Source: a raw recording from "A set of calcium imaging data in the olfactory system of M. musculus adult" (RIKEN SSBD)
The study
In vivo two-photon GCaMP imaging of the adult mouse olfactory system (sensory neuron cell bodies, their axon terminals in olfactory bulb glomeruli, and mitral/tufted cells), comparing activity during nasal airflow and during odors.

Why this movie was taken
It is one trial (trial 2, field posterior2, airflow rate 200, probably mL/min) of a set repeated at rates 100, 200 and 300. GCaMP (variant not recorded) is in olfactory sensory neuron axon terminals in glomeruli; it brightens when calcium rises. Both panels show the same 509 x 509 µm field, 1.99 µm per pixel. Left: fluorescence in gray, fixed contrast. Right: dF/F against the mean of 0-9 s, 4 µm blur: black no change, red +12%, yellow +32%, white +60% or more, blue -10%, cyan -20%. There are 104 frames, 0.429 s apart, 0.0 to 44.2 s of a 45 s recording. Airflow times are not recorded; onset near 13 s is only inferred from sampled trials of the series, and the end is unknown. Frames are a 3-frame running mean, without motion or bleaching correction; detector offset is not subtracted. The scan is too slow to resolve sniffs, and fast flicker or banding may be aliasing.

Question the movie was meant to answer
Does calcium in the sensory axon terminals change with nasal airflow, and if so where and when?

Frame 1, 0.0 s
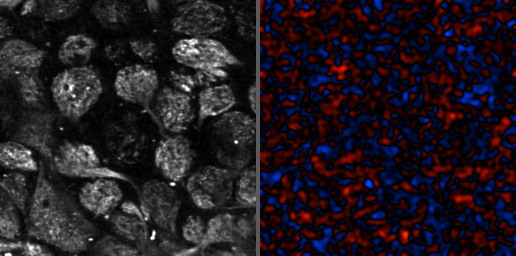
The axon terminals of olfactory sensory neurons are at rest here, gathered into glomeruli on the surface of the olfactory bulb. Each rounded, GCaMP-filled ball of neuropil, mostly about 60 to 100 µm across, is one glomerulus. From other work, each collects axons from neurons expressing the same odorant receptor, which release glutamate onto mitral, tufted and periglomerular cells. Tapering strands that run into several glomeruli are probably axon bundles arriving from the nerve layer. The dark gaps between them probably hold unlabelled periglomerular cells, glia and vessels.

When spikes reach a terminal, voltage-gated channels admit calcium and GCaMP brightens. Odors drive this, but many sensory neurons are also known to respond to mechanical force, so airflow alone may excite them. The trial asks which glomeruli, if any, respond to flow, and when.

For now, no glomerulus stands out from its baseline: small rises and falls are scattered across glomeruli and gaps alike, as expected from noise, without following any glomerular outline. Resting brightness does differ between glomeruli, but this could reflect GCaMP expression, axon density or depth as much as resting calcium, so it does not predict which will respond.

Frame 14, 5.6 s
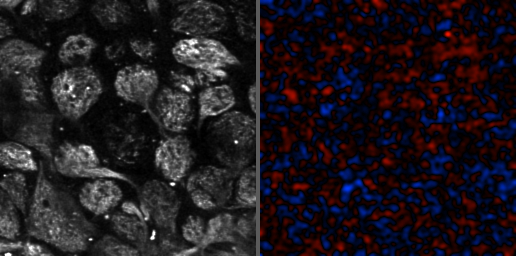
The sensory axon terminals remain close to their resting calcium level, and no glomerulus shows a clear, sustained response over these 5.6 s. Most small rises and dips still change place from frame to frame and cross the borders between glomeruli and gaps.

One possible exception is the brightest large glomerulus, where GCaMP averages about 3% above baseline at both 4.7 and 5.6 s, after a dip of about 2% near 3 s. A glomerulus farther across the field follows the same dip and rise, but has largely faded by 5.6 s. These could be small bouts of spontaneous or breathing-linked spiking in the axons converging there. However, the rises sit within a broad band of slight brightening, so slow-scan aliasing or slight tissue movement explains them equally well, and I would not call them events yet.

The glomeruli keep their shapes and positions, so this quiet stretch gives a usable baseline for judging any later airflow response.

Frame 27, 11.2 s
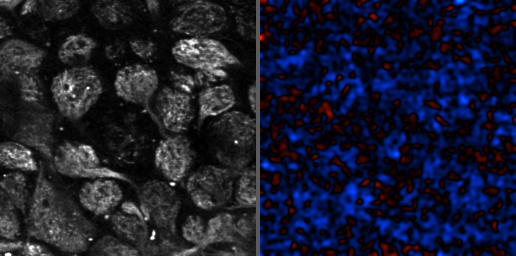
The sensory axon terminals are still without any clear activation: through 11.2 s no glomerulus brightens and stays bright. The weak rise in the brightest large glomerulus has gone by 7.3 s, returns faintly around 8.6 to 9.4 s, at only 2 to 3%, and is gone again at 11.2 s, so it still gives no good evidence of spiking there.

What is new at 11.2 s is a shallow fall over much of the field, averaging 2 to 3% in the brighter glomeruli and under 1% in the darkest gaps. It crosses the borders of glomeruli, so selective silencing of particular receptor-defined axons is unlikely. A shared drop in breathing-linked firing could lower many terminals together. A brief focus or gain change would look the same, because the detector offset mutes any change in dark areas. The fall developed within about a second, too quickly for steady bleaching. One round glomerulus in the lower part of the field has been slightly low, on and off, since 5.6 s, for reasons the movie does not settle.

If the inferred onset near 13 s is right, this is still pre-airflow activity, and a real response should rise above this dip and follow glomerular outlines.

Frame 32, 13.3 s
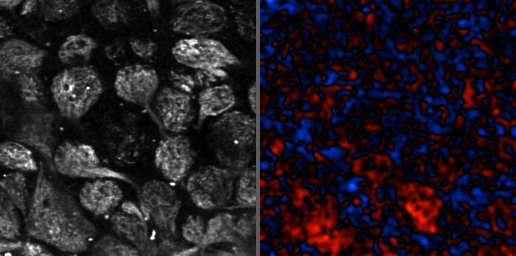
Sensory axon terminals in two glomeruli are now beginning to load with calcium, the first activation in this trial that follows glomerular outlines. GCaMP rises by about 4 to 6% on average, and more in patches, in the large, roughly triangular glomerulus and in a smaller one across the lower field. Neither stood out at 12.9 s, so the onset is abrupt, although frame averaging blurs its timing by about one frame and understates its first size.

The round glomerulus lying between them stays near or below baseline, and tissue position is unchanged, so movement or a field-wide brightness change is unlikely. The selectivity suggests that only some receptor-defined axon populations have begun firing. The timing fits the inferred airflow onset, making mechanical excitation plausible, but trace odor or a spontaneous burst remains possible. Both responders were fairly dim at rest, so resting brightness does not mark responsiveness.

The shallow dip at 11.2 s has reversed, as a passing fluctuation would.

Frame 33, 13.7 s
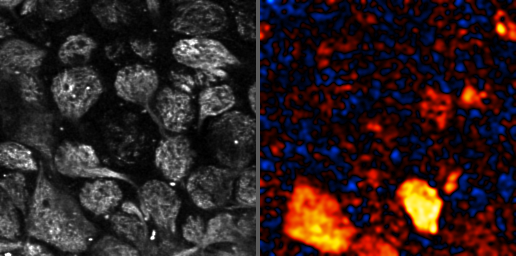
Calcium is now climbing steeply in the axon terminals of the two responding glomeruli, which confirms the activation first seen at 13.3 s. GCaMP averages about 36% above baseline in the smaller one and 21% in the triangular one, filling each nearly to its border. Many axons of each receptor type are therefore probably firing together, with calcium entering faster than terminals can clear it. This step is several times larger than the first, so the rise is steepening rather than being one instantaneous jump spread evenly by frame averaging.

Other rises appear, of roughly 7 to 18%: at the upper corner of the field, in part of a small bright glomerulus, in its round neighbour, at the lower edge beside the triangular glomerulus, and in a narrow strip of neuropil beside the strongest responder. They may be later or simply smaller responses, and need to persist to count.

The round glomerulus between the two strong responders remains near baseline, so the drive is still selective. Airflow-evoked mechanical excitation fits, but trace odor does too.

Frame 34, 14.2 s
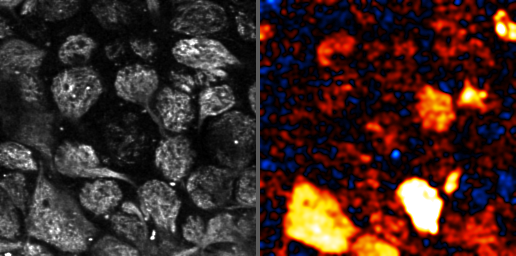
Recruitment is spreading among the sensory axon terminals: the weak rises at 13.7 s have grown and now count as responses. GCaMP reaches about 20% in the round glomerulus beside the small bright one, and roughly 30 to 40% in part of that bright glomerulus, at the upper corner and at the lower edge. The narrow strip of neuropil beside the strongest responder climbs to about 40%, yet the glomerulus it borders stays near or slightly below baseline, so the strip probably holds separate axons. A ring-like rise of roughly 10% in a small upper glomerulus is tentative.

The smaller strong responder now reaches the 60% display limit, and the triangular one about 38%. Their increments are unequal, small at first and then large, whereas averaging three frames would turn a single jump into equal ones. Calcium is therefore building up over more than one frame, probably through continued firing and slow GCaMP kinetics.

Different receptor populations are probably driven to different degrees. The round glomerulus between the strong responders has risen by only about 4%, arguing against a field-wide artefact but not separating airflow from trace odor.

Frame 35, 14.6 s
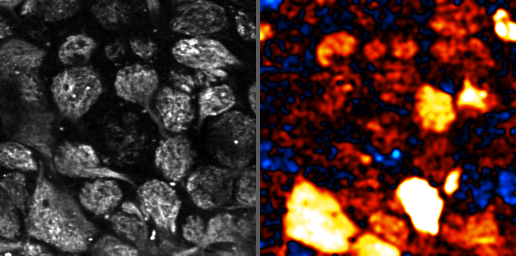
Activation is broadening: weakly driven axon populations are joining while the strong responders keep loading calcium. In the upper field, the small ring-like glomerulus reaches about 15%, so that tentative response now looks real, and its two small, dim neighbours rise to about 12%. Similar weak rises, near 18%, fill a glomerulus between the two strongest responders and another near the lower corner, while the large upper glomeruli brighten patchily by under 10%. These receptor types are probably less sensitive or start later; a slow climb out of the noise cannot separate the two.

The round glomerulus beside the small bright one reaches about 34%, and the triangular one about 51%. The small bright glomerulus, the upper corner and the lower edge are near 50%. The strongest responder is at the display limit, but its fluorescence shows calcium still accumulating, probably through continued firing and slow GCaMP kinetics.

Even the round glomerulus between the strong responders has risen by about 7%, so it is weakly driven rather than silent. The gaps stay mixed and some glomeruli remain at or below baseline, so recruitment is wider but still graded.

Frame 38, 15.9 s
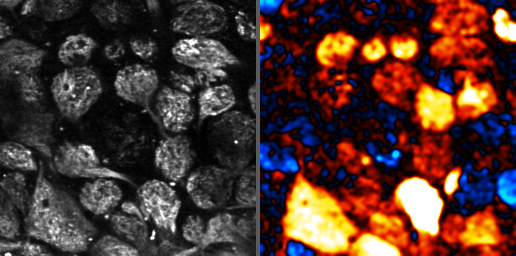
Calcium in the sensory terminals is moving from rapid recruitment to a maintained, more sharply patterned state. The triangular glomerulus peaked near 52% at about 15.0 s and has already eased to 47%, while the round one beside the small bright glomerulus levels off near 40%. Entry and clearance probably roughly balance in one, and entry is starting to wane in the other. The strongest responder is above the dF/F display limit, but its fluorescence shows calcium still creeping up to a plateau here.

The three small upper glomeruli instead climb from roughly 12-15% to 27-39%, much of it by 15.4 s, and a lower-corner glomerulus reaches 25%. They approach the round responder, so they were late or slow rather than simply weak. Their receptor neurons may sit where the stimulus arrives later, or may need longer drive. The large upper glomeruli fill more evenly but stay near 11%.

Meanwhile, a glomerulus at the edge near the strongest responder falls from 6% to about 14% below baseline, and partly visible glomeruli at two corners fall by 10 to 15%. These dips began only after the responders rose, so reduced resting firing or presynaptic inhibition is plausible. The tissue has moved sideways by only about 0.2 µm, too little to darken whole glomeruli.

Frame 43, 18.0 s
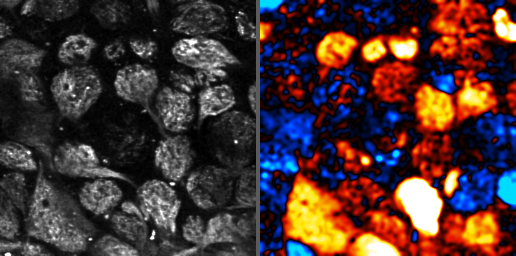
The response is splitting into different time courses, with some axon populations losing calcium while others hold or gain. In the triangular glomerulus, GCaMP slides from about 47% to 32%, and its round counterpart in the upper field from 39% to 29%. The strongest responder is also past its peak: although still off the dF/F scale, its fluorescence rise has shrunk by about 15%, and the upper-corner responder's by a similar share. Yet of the three small upper glomeruli one climbs to about 54%, another gains slightly and the third roughly holds.

These opposite trends argue against bleaching or a common focus change. Sensory adaptation could explain the declines, as could presynaptic inhibition, which in other work is mediated by GABA and dopamine from juxtaglomerular cells acting on the axon terminals (PMC7304284).

The dips deepen, to the 20% display limit at the edge and nearly so in two corner glomeruli. A dim patch across the field and the glomerulus below it fall to about 9% below baseline. The dips fill outlines rather than tracing rims, whereas the tissue has shifted sideways by only about 0.5 µm, so suppressed baseline firing is more plausible than sideways drift.

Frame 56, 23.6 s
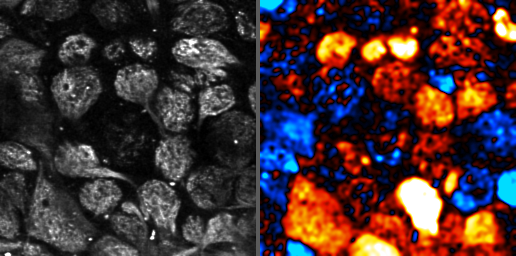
The sensory axon terminals have settled into a maintained, selective response that is slowly adapting in some populations. GCaMP in the triangular glomerulus eases from about 32% to 19%, in the round responder from 29% to 20%, and in its small bright neighbour from 43% to 30%. The strongest responder stays off the dF/F scale, yet its fluorescence rise has sunk to roughly 60% of its peak, so it adapts too. The three small upper glomeruli lose nothing. With no abrupt collective fall, the stimulus probably continues, and calcium entry is waning at receptor-specific rates, through sensory adaptation or presynaptic inhibition.

The opposite response also matures. The dim patch deepens from about 9% to 13%, mostly by 20.6 s, then holds, while the neighbouring glomerulus below it stays about as low. A large round glomerulus that was mixed at 18.0 s becomes faintly but repeatedly negative. Small paired rises and falls nearby show a slight sideways tissue offset, about 0.6 µm. However, the main dips fill whole glomeruli whose internal texture is preserved, and they recur in repeat trials of this field, so suppressed resting input is the better reading.

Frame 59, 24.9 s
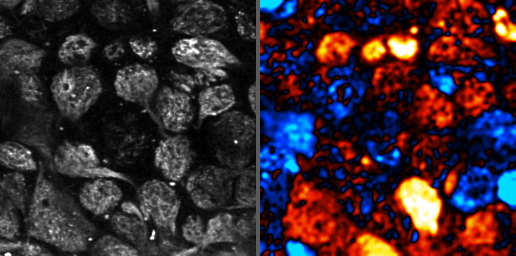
Calcium is now falling together across most responding sensory terminals, a change from the receptor-by-receptor adaptation seen until 23.6 s. Over only 1.3 s, GCaMP in the round responder drops from roughly 20% to 10%, in its small bright neighbour from 30% to 12%, in the triangular glomerulus from 19% to 9%, and in the lower-corner and ring-like ones by 10 to 15 points. The strongest responder comes back on scale, near 52%, after losing over a third of its remaining rise.

Spiking has probably dropped or stopped, leaving pumps and exchangers to clear calcium while GCaMP unbinds it. Airflow ending near 23 to 24 s would explain this, and in other trials of this field calcium falls at about the same moment, as a timed stimulus would make it. Of the two smallest upper glomeruli, one barely fades and the other loses about a quarter of its rise, so their axons may fire longer or clear calcium more slowly.

Some quiet glomeruli dip slightly too, but the larger losses follow responder outlines. The suppressed glomeruli still lie near their lowest level. Only the one below the dim patch has begun to ease upward, by about 2%, so it is too early to judge any rebound.

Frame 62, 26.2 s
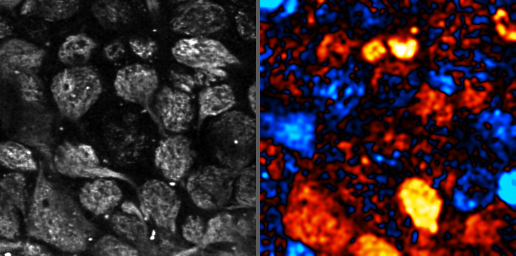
Calcium is still leaving the sensory terminals, but at different rates. The strongest responder falls from about 52% to 37%, the ring-like upper glomerulus from roughly 16% to 8%, and the upper-corner responder halves, to about 16%. The large upper glomeruli are almost back at baseline. Their smooth decline, without renewed climbs, fits clearance after the drive has weakened or ended. The two smallest upper glomeruli lose only about 5 points each, so their axons probably still fire or clear calcium slowly.

The triangular glomerulus stops falling at about 9% and edges up to 12%, and the round responder and its small bright neighbour level off near 10%. In these axons the fast loss is already over.

Some suppressed terminals now begin to recover. The glomerulus below the dim patch climbs from about 9% below baseline to just above it, and the one near the strongest responder becomes less negative. This supports suppressed resting input that is lifting as the drive ends. Yet the patch and the edge glomerulus stay low, and the large round glomerulus deepens slightly, so release is not uniform.

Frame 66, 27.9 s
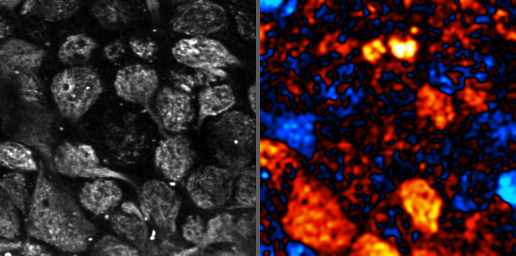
The axons of one suppressed glomerulus are now overshooting their resting calcium while most strong responders keep clearing theirs. In the glomerulus bordering the dim patch from below, GCaMP climbs steadily from about 2% to 12%, filling most of its outline. It was about 11% below baseline at 23.6 s, so this looks like rebound: suppressed firing or presynaptic calcium entry is probably released as the stimulus ends. Delayed excitation remains possible, but tissue shift is not a good explanation, because the tissue stays put while the signal climbs and the same overshoot follows the fall in repeat trials at this flow rate.

The dim patch also recovers, from about 14% to 10% below baseline, and the glomerulus near the strongest responder becomes less negative. The edge glomerulus stays low on the dF/F scale, although its fluorescence has begun to return.

The strongest responder falls from about 37% to 22%, and the upper-corner and lower-corner responders fade to about 5%, consistent with continuing clearance. Yet the triangular glomerulus, the round responder and its small bright neighbour rise by a few percent, and the two smallest upper glomeruli roughly hold, so some axons probably still fire.

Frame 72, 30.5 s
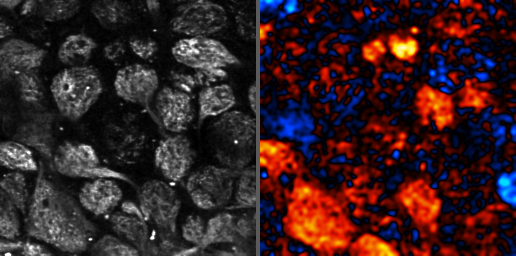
Calcium in the terminals is converging on a modest elevation rather than returning together to rest. In the strongest responder, GCaMP falls smoothly from about 22% to 14% above baseline. Since 24.5 s it has decayed with a time constant near 3.7 s, while the upper-corner responder decayed about twice as fast, near 1.7 s, and is already at rest. The indicator can therefore report a quicker fall, so the strongest responder's axons probably taper off their firing or clear calcium more slowly. The two smallest upper glomeruli now fade too, each losing 10 points or more.

The triangular glomerulus and the round responder instead creep to about 15%, from lows near 9% at about 25 s. Clearance alone cannot do this, so firing or presynaptic calcium entry may be recovering from adaptation or inhibition.

Suppressed terminals keep recovering: the dim patch shallows to about 6% below baseline, the edge glomerulus to about 13%, and the one near the strongest responder is back at rest. The overshooting glomerulus reaches about 14%, so its rebound is sustained, which also leaves delayed excitation open.

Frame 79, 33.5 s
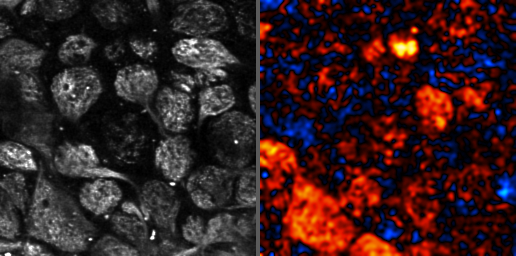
The axons of the strongest responder have almost finished clearing their calcium. GCaMP there drops from about 14% to 5% above baseline, mostly by 32.6 s, leaving a patchy, rim-like remnant. This is at least as fast as its earlier decay, so residual firing has probably nearly ceased.

The round glomerulus beside it does the opposite. After a brief rise to about 9% early in the response, it had fallen back to baseline by 25 s. Its terminals have since climbed again, to about 7% by 30.5 s and 8% now, filling most of the outline. Weak rebound from suppressed input is possible, as is delayed excitation; the tissue shows no measurable step in position that would produce it.

The triangular glomerulus, the round upper responder and the overshooting glomerulus hold near 14%. One of the two smallest upper glomeruli stays near 36% while its neighbour fades to about 12%, so elevated calcium persists selectively. If airflow did stop near 24 s, some axons probably still fire. The dim patch and edge glomerulus keep recovering slowly toward baseline.

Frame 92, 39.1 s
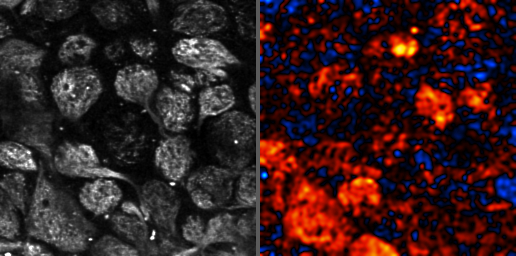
The axons of the round glomerulus between the two original strong responders keep gaining calcium. GCaMP there climbs from about 8% to 12%, mostly between 35 and 37.3 s, then holds. The gain is strongest in a crescent along its upper border, about 16%, and the nearby axon bundle and the upper rim of the large, bright round glomerulus brighten slightly. Such aligned edge gains suggest a small tissue shift, but the sideways movement over this interval is only about 0.2 µm, enough for a percent or so on the crescent. The interior also stands near 10%, so most of the rise is probably real calcium entry, unless the focus has changed slightly.

The strongest responder is now essentially at rest, as expected once firing stops. The overshooting glomerulus eases from about 14% to 10%, and the triangular one from 14% to 11%, so their late elevation is subsiding. The round upper responder holds near 12%, while the persistent small upper glomerulus falls from about 36% to 26%, so even its long-lasting firing or slow clearance is running down.

The dim patch nears baseline, and the edge glomerulus, about 6% low, is still recovering slowly.

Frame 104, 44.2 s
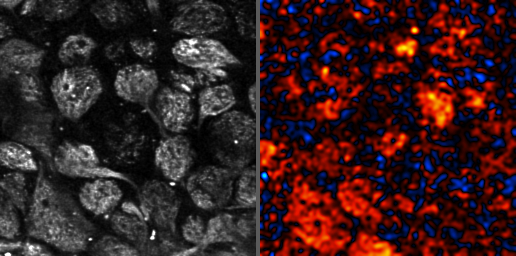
Sensory axon terminals are losing part of their residual calcium as the recording ends, but selected glomeruli remain above rest. In the persistent small upper glomerulus, GCaMP keeps easing, from about 26% to 21%, and the small bright one falls to roughly 10%. Yet the round upper responder, the lower-edge glomerulus and, more weakly, the triangular one largely hold, at about 15%, 17% and 9%, so their axons may still be firing above their earlier rate, though a slow change of focus could add to this.

In the round glomerulus between the original strong responders, the bright upper crescent fades by 42.5 s along with the axon bundle above it. Sideways position hardly changes then, so falling calcium or a slight focus change is likelier than a sideways shift reversing. An even rise of about 8% remains inside, which better fits weak real calcium entry.

The edge glomerulus has nearly recovered, ending about 5% below baseline, and the overshooting one has subsided to about 7% above it. Both are approaching rest slowly, some 20 s after most responders fell, so release from suppression is slow.

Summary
Each glomerulus gathers axon terminals of sensory neurons that, from other work, share one odorant receptor; spikes admit calcium, which GCaMP reports. Until 12.9 s the terminals stayed near rest. At 13.3 s two glomeruli, both fairly dim at rest, began loading calcium abruptly. By 14.6 s others had joined, and three small upper glomeruli climbed later, two of them not half-risen until 15 to 16 s. The strongest passed the 60% display limit and peaked near 15.9 s, while some glomeruli fell below baseline from about 14.5 s.

From 15.9 to 23.6 s the response was maintained but diverged: the triangular glomerulus declined from 47% to 19% and the strongest lost over a third of its rise, probably through adaptation or presynaptic inhibition, while two small upper glomeruli rose further. From about 24 s most responders fell together, suggesting that drive had weakened or ended. The upper-corner responder decayed with a time constant near 1.7 s and the strongest near 3.7 s. One suppressed glomerulus overshot to 12% by 27.9 s and about 15% afterwards; other dips recovered over 10 to 20 s. At 44.2 s several responders remained modestly elevated, through continued firing, slow clearance or a change of focus.

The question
The movie answers this partly. Terminal calcium clearly changes, and where and when are well shown: selected glomeruli rise from 13.3 s (13.7 s frame), the pattern is broad and graded by 18.0 s, and most responders fall from about 24 s (24.9 s frame). Glomerular outlines, opposite changes in neighbours and brightening in the raw fluorescence argue against a field-wide artefact. Sideways movement stays near 0.5 µm, too little to explain the changes; focus was not tracked. Five other trials of this field, at rates 100 to 300, give the same onset, the same fall near 24 s and largely the same map.

The link to airflow is therefore strong in timing but still indirect, because airflow times are not recorded. In other work, airflow drives about half of glomeruli, to receptor-specific degrees (PMC13116878), which fits. Trace odor or altered breathing could also drive these axons. Sustained responses were weaker in the one trial checked at rate 100, but one trial cannot establish dependence on rate.

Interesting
1. Receptor populations differ in timing. The small upper glomeruli rise later, and one is still about 21% above rest at 44.2 s. Receptor sensitivity or neuron position in the nose could explain this. I am fairly sure of both, since repeat trials show them, but not of the cause. Test: faster imaging with recorded airflow and receptor-tagged glomeruli.

2. Some terminals fall below baseline during the response, and one then overshoots. This could be suppressed resting input followed by rebound. I have good confidence in the dips, which recur in every trial checked, and moderate confidence in the cause. The overshoot recurs at rates 100 and 200, but is only 3 to 6% in the two trials at 300. Test: a calcium-insensitive reference dye, then block GABA-B and D2 receptors.

3. The triangular glomerulus declines while others hold, then partly recovers after 25 s, suggesting receptor-specific adaptation or presynaptic inhibition that lifts. I am fairly sure of the divergence, not its cause. Test: image cell bodies of the same receptor type, where a matching decline would favour adaptation in the nose, and block presynaptic inhibition in the bulb.

